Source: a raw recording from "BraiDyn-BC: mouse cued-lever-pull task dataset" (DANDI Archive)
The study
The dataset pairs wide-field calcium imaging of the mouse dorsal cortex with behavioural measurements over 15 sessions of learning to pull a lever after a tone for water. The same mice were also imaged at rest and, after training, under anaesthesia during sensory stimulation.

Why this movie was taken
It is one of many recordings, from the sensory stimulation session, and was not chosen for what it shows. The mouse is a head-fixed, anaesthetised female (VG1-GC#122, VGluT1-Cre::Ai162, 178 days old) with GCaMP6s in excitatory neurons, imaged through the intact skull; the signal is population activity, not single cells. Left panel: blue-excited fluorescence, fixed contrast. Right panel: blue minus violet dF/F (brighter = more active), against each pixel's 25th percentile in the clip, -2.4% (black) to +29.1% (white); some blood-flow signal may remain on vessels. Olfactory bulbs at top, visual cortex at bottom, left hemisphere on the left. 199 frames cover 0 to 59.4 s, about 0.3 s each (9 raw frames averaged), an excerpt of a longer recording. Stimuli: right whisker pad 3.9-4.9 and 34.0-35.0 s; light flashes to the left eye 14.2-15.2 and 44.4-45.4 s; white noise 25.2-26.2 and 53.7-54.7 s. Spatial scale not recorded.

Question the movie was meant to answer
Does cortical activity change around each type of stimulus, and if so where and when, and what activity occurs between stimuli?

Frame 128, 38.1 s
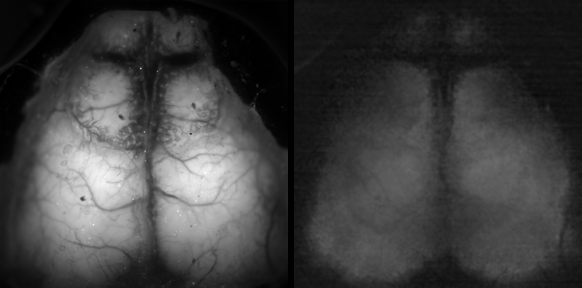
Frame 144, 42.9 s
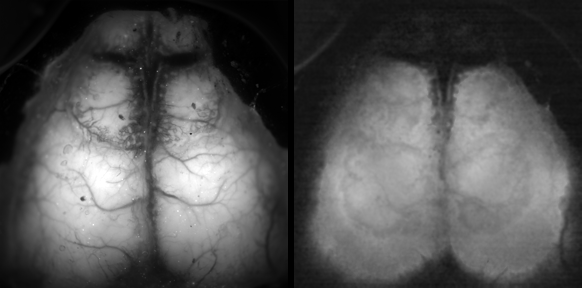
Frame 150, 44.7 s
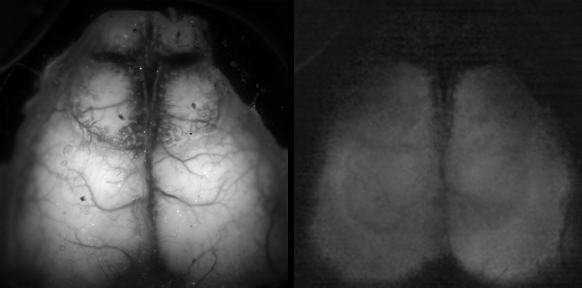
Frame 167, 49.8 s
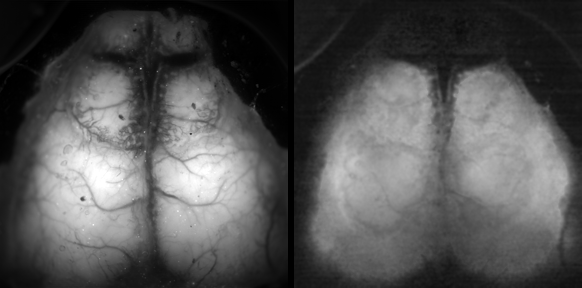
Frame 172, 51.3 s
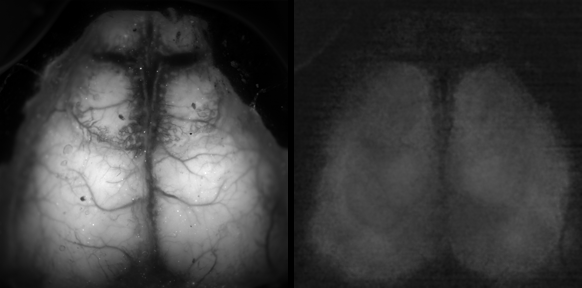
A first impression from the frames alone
A flash to one eye leaves a paired visual-cortex island that outlasts the light by about 2.5 s and peaks a second time. Seen: right posterior cortex rises first, at 44.7 s. The left becomes a compact, bright patch by 45.6 s. Both sides strengthen again to about 46.2-46.5 s and remain alone above baseline at 47.4 s, when the broad right response has narrowed to a lateral patch roughly mirroring the left. Known: left-eye input is mostly crossed, and GCaMP6s decays slowly. Slow decay cannot explain a renewed rise after offset. Inference: a local active phase confined to visual cortex, perhaps held by callosal coupling of the lateral binocular zone or by a thalamocortical off or rebound response. The compact ipsilateral patch is not explained by the background.

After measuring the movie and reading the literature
One-eye flash relights paired visual-cortex patches after lights-off
After one of five light flashes in three anaesthetised mice, activity stayed in the visual cortex of both hemispheres alone, and after the light stopped it strengthened again in two outer patches for about a second; why it did so is untested.

The isolated pattern followed one of five flashes in three anaesthetised mice, and no test of its cause was possible. That comes first because the event itself is striking.

A flickering red light reached the left eye at 44.4-45.4 s, 0.3 s after the anterior cortex had ended a global active state. Right posterior cortex brightened first, as expected from crossed vision, and by 45.0 s visual cortex of both hemispheres was active. Everything else simply decayed. The right side then dimmed while a compact left patch kept rising. After the light stopped, both lateral areas climbed to 13-14% at 46.5 s. The weaker patch exceeded anterior cortex by 13.1 points, against at most 1.1 outside the flash periods in this movie.

The signal is real. The blue panel alone shows it, implied violet barely changes, and motion, saturation and light leak are absent. With decay factors from 0.70 to 0.82 the right side always dips and returns; the left dip is shallow. Drive ends about 1.4-1.7 s after the light; the rest of the claimed 2.5 s is decay.

My leading explanation, at about even odds, is brain state. The same mouse's other flash came after 4.8 s of quiet and was followed by a cortex-wide wave carrying lateral visual hot spots. State-dependent spread and refractoriness of about 2 s are known in sedated mice (PMC9722264), and the 1.2 s between phases equals the usual sub-peak spacing in active states here. But that is one flash in each state. Anterior cortex sometimes re-ignited within 1.5 s (3 of 10 gaps), and white noise after 3.3 s of quiet started no prompt wave. Refractoriness also leaves the lateral concentration unexplained.

A left patch from left-eye light is expected in binocular visual cortex, with callosal help (PMC4144898; PMC7171107), though the area is inferred without a map. Stray light to the right eye is not excluded. An offset rebound is possible; the known late V1 response was found in awake mice and not evident for flashes over 200 ms (PMC4537103). A coincident spontaneous event is possible too: the other mice show strong paired posterior activity without flashes, rarely isolated, and the posterior pattern here resembles some spontaneous frames.

The source paper reports right occipital activation from trial-averaged maps. What is left as new is a single bilateral, laterally concentrated second phase with the rest of cortex silent. The one-minute excerpt, not the processing, is the main limit; averaging all flashes by prior state would settle it.

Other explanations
1. Off or post-inhibitory rebound locked to light offset (about 20%). For: second drive peak 0.8-1.1 s after offset. Against: late for an off response; not shown in the other flashes; the awake late V1 response was not evident for flashes over 200 ms (PMC4537103). Untested: flash duration.

2. Spontaneous posterior event overlapping the flash response (about 20%). For: in the other two mice paired posterior cortex exceeded anterior cortex by up to 14.3 and 10.3 points outside flash windows, and one flash-free frame (45.3 s, rec_16131051) met a loose isolation criterion. Against: in this mouse nothing flash-free was comparable (1.1), and the first phase began on the correct side just after onset.

3. Stray red light reaching the right eye (about 25% as a contributor to the left side; compatible with all the others). For: no shielding of the right eye in the passages read; left medial visual cortex also rose at 45.0 s. Against: right-side lead. Untested.

4. Callosal drive or holding of the left patch (open, untested). For: silencing opposite V1 cuts ipsilateral-eye responses by 18% (PMC4144898), and callosal input affects monocular and binocular neurons (PMC7171107). Against: PMC7171107 finds it insufficient without ipsilateral thalamus, and the left patch stayed up while the right dipped.

5. Indicator decay, blood flow or motion as source of the renewed rise (under 3%). Decay does explain the tail.

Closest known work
Nearest: PMC9722264 (passages opened). Same: LED flash, sedated mice, wide-field calcium; confined responses in one state, cortex-wide waves in another, refractoriness near 2 s. Differs: 10 ms flashes; no paired lateral second phase in the passages read. Left as new: the second, bilateral, laterally concentrated phase while the rest of cortex is silent, in one event.

PMC4537103 (passages opened): early then late (0.4-2 s) V1 response. Differs: awake, 17-50 ms gratings, not evident over 200 ms, VSD of the right hemisphere only.

PMC4144898 (passages opened): ipsilateral-eye response in binocular V1, amplified by the opposite cortex. It makes a left lateral response to the left eye expected. No late phase in the passages read.

PMC7171107 (passages opened): callosal input works only together with ipsilateral thalamus. Differs: spiking of single cells, no late phase in the passages read.

PMC6510533 (passages opened): bilateral ongoing activity, weaker in monocular V1. Differs: awake, task.

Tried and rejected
- Processing: blue minus violet cannot create the second rise, since the blue panel shows it; the 25th-percentile baseline adds a constant per pixel and cannot create a change in time; 9-frame (0.3 s) averaging spans three whole cycles of the 10 Hz light and blurs timing only. Excerpting can: 60 s holds two flashes, so a rare coincidence cannot be separated from a recurring response. Different baselines in each clip also limit comparison across mice.
- Leak, motion, saturation, repeats: none found.
- Decay factor 0.70-0.82: right dip and return survive; left dip is shallow throughout.
- Replication: the late-drive statistic is highest of all times for the 44.4 s flash but at the 55th-80th percentile for the other four. It penalises global waves and can miss a late patch within one.
- Flash-free search: none in this mouse, 1 loose frame in rec_16131051, none in rec_16130892.
- Refractory test: weakened by 3 of 10 gaps shorter than 1.8 s.
- Pattern specificity: not flash-specific posteriorly.
- Awake movies were not opened: no flashes.

